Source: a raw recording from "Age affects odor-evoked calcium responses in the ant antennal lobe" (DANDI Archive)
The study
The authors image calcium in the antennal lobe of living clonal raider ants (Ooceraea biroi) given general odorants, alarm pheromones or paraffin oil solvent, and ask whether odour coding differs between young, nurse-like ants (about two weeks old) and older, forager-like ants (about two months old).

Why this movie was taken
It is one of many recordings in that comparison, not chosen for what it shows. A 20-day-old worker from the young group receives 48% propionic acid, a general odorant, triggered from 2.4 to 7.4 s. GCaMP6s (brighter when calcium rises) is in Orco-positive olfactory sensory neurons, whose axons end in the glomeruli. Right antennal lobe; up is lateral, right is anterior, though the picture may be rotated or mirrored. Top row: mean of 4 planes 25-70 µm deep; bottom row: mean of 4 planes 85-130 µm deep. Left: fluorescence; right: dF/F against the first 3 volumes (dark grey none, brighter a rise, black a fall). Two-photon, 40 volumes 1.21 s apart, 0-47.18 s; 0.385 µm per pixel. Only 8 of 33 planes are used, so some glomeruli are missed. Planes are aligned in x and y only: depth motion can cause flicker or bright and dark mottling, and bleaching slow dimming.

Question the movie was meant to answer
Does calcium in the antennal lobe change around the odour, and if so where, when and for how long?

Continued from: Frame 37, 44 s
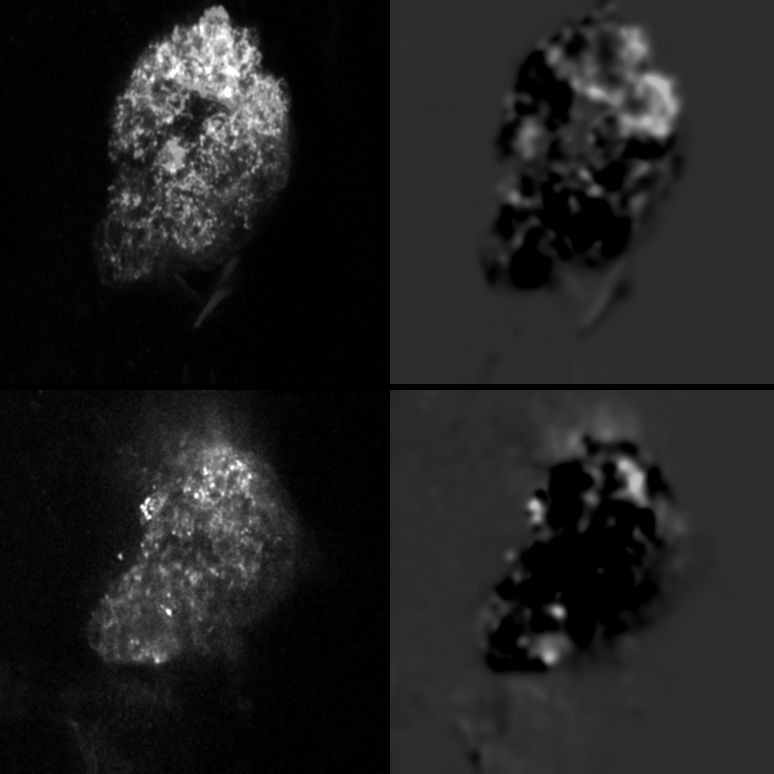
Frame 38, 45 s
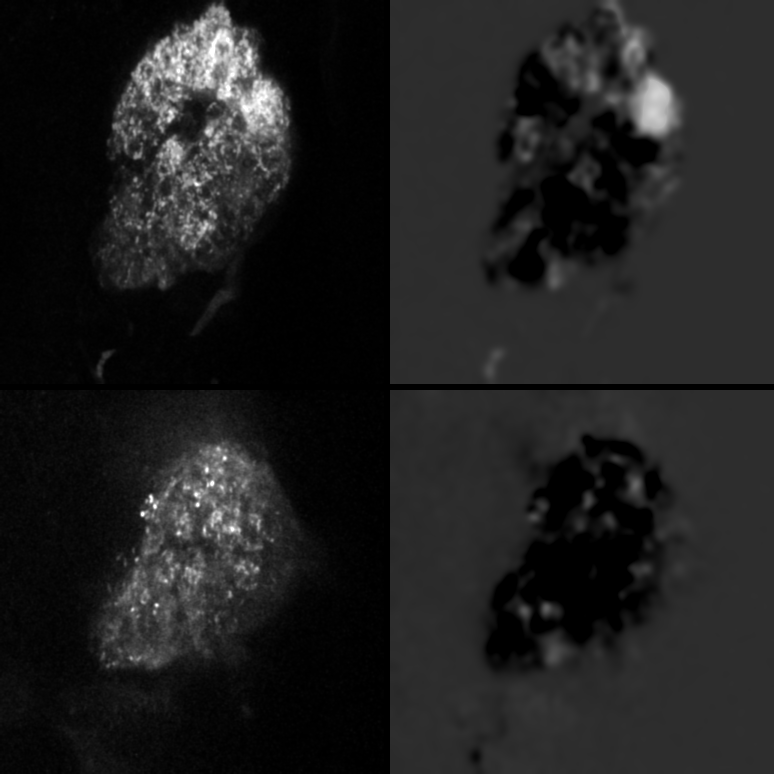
The lobe swings back in a single volume to nearly the position it held at 41-42 s, and its sensory terminals change in opposite directions at the two depths, repeating the exchange seen at 40-41 s. In the shallow planes, the anterior group turns from a bright rim back into a compact, filled rise, about double its baseline, as ring-like glomerular outlines sharpen around a darker core. In the deep planes, the anterolateral and medial-edge patches and posterior puncta all weaken, while the central loss persists.

Synchronous firing changes could do some of this, but would not bring a curved process outside the lobe back into the shallow planes. It was in view at 42 s and gone at 44 s, so position sets this exchange. The same process also showed at 0, 1, 4, 13 and 16-17 s, and at 4 s the anterior group was slightly below baseline. The process therefore marks the fast swing but not the state of that group, whose slow rise since 8 s needs something more: gradual drift, deformation of the lobe or a change in the terminals themselves. Displaced, densely labelled terminals remain the likelier reading, although ongoing activity in them is possible about 38 s after the pulse.

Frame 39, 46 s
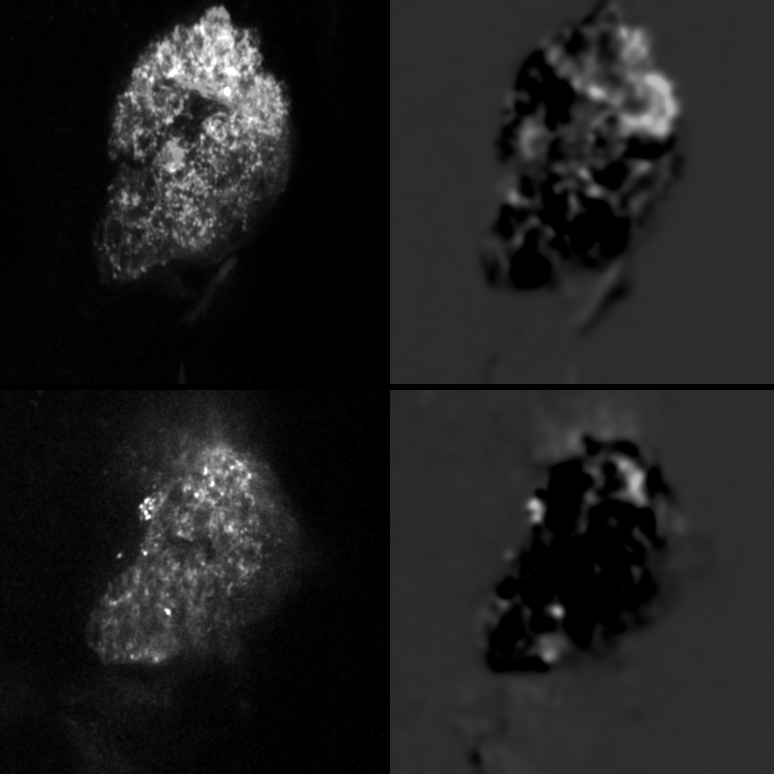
The lobe swings back again within one volume, and the shallow anterior group returns to the bright rim around a dimmer middle seen at 44 s. Its axons change from hazy to crisply granular as this happens. Terminals that had stopped firing should fade in place as calcium cleared; a form that flips back and forth fits tissue sliding between two positions better.

The deep lobe again moves oppositely: the anterolateral patch and the posterior cluster of puncta brighten together, while the central loss persists. Outside the lobe, the curved process leaves the shallow planes, and the process medial to the lobe gains a bright edge beside a dark one, as expected from displacement.

About 39 s after the pulse, no Orco-positive input in these planes has shown a convincing odour-locked rise. Sensing of the acid through other receptors could explain that, but movement may hide weak responses, and unsampled glomeruli may have responded.

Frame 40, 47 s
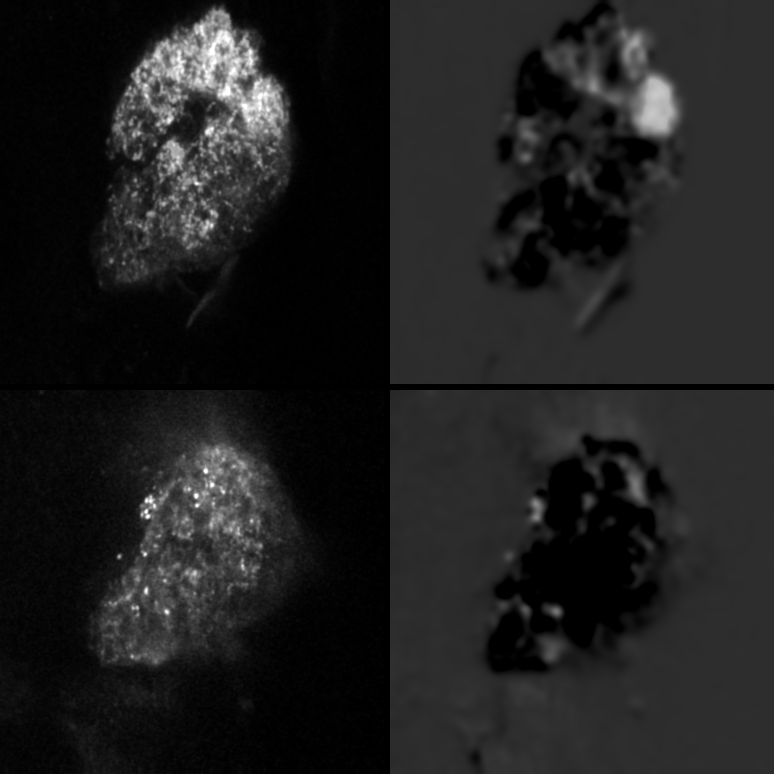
The lobe swings again in the last volume, and the shallow anterior group turns from a rim back into a compact, filled rise with a sharp border, about 40 s after the pulse. Its shape now resembles a whole glomerulus, so ongoing activity there cannot be dismissed. However, its axons become hazier as the unlabelled core darkens and the process medial to the lobe sharpens, so a new slice through densely labelled terminals is likelier. The deep anterolateral patch weakens, as in the earlier swings.

The group has alternated between rim and filled forms in each volume since 44 s. A body rhythm, perhaps pumping or muscle contraction, sampled too slowly to resolve, could do this. The curved process does not clearly return, and the lobe looks more like it did at 39 s than at 45 s, so the swing is not an exact repeat.

Overall, no glomerulus in these planes rises promptly with the odour and then decays. The change best tied to the odour is the fall in Orco-positive terminals, which began around 5 s and levelled off by about 15 s. Deep signal is still about a third below baseline, while the shallow lobe, even without the anterior group, has regained roughly half its loss. Suppressed firing or presynaptic inhibition is the likelier main cause, with displacement shaping local patches and bleaching adding some loss.

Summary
Odorants that open Orco-receptor channels in the antenna make sensory neurons fire, and calcium then enters their terminals in the antennal lobe. GCaMP6s reports this input; projection neurons and local interneurons are unlabelled.

The terminals were densely labelled at both depths, and the brain was already moving before odour. During the pulse (2.4-7.4 s), no glomerulus rose promptly and then decayed. Instead, signal began to fall at about 5 s and reached 28% below baseline in the deep lobe and 19% in the shallow lobe by 12 s. It levelled off by about 15 s. The deep glomeruli kept their outlines as they dimmed. Deep signal stayed 25-35% below baseline to the end; the shallow lobe partly recovered after 30 s. A shallow anterior group rose from about 8 s and kept climbing, to roughly double its baseline by 41-47 s. From 44 s it alternated between rim and filled forms in successive volumes.

The lobe-wide fall is probably an odour-driven loss of signal in Orco-positive terminals. Tissue displacement shaped many local patches and the late swings, and bleaching may add to the loss.

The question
Yes, probably: GCaMP6s falls around the odour. It starts about 2.4 s after the trigger, the same lag at which this ant's deep terminals begin to brighten in an isopropanol trial. It involves most of both depths and outlasts the pulse by tens of seconds. A second propionic acid trial in this ant and trials in two other ants show similar falls that level off, and the deep pattern of losses and gains in this ant's two trials is alike. In another ant given the alarm pheromone 4-methyl-3-heptanol, the dimming by 12 s was much smaller, about 5-8%. These comparisons make drift or bleaching alone unlikely. Whether the fall means less calcium is not proven: a repeatable movement, or GCaMP dimming in acidified axons, could contribute, and no solvent trial was compared.

No large, prompt excitatory response is visible, and it is not because the terminals cannot respond: isopropanol raises the deep signal about fivefold in the same ant. Weak, brief or unsampled rises remain possible.

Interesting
1. Propionic acid seems to suppress Orco-positive input across most of the lobe (moderate confidence). In *Drosophila*, inhibitory odours reduce the resting activity of odorant receptors and basal firing (PMC5676773); GABAergic presynaptic inhibition, perhaps driven by ionotropic-receptor neurons, is another candidate. In mosquitoes, receptors that use Ir8a detect many carboxylic acids (PMC12193925). Antennal recordings, GABA receptor blockers, a pH-sensitive marker and solvent trials would separate these.

2. The deep anterolateral and medial-edge patches rise late in both propionic acid trials of this ant, so they may be excited inputs, but they also swing with tissue position (low confidence). The shallow anterior group did not rise in the second trial and changes form with movement, so displaced terminals are likelier there (moderate confidence). Depth-registered volumes with a calcium-insensitive red marker would test both.

3. Some deep glomeruli look like rings at 0 s, suggesting that Orco-positive axons end mainly in an outer shell, as in honeybee glomeruli (moderate confidence; slice position also shapes the outline). Fixed, high-resolution stacks with synaptic and projection-neuron labels would show what fills the core.

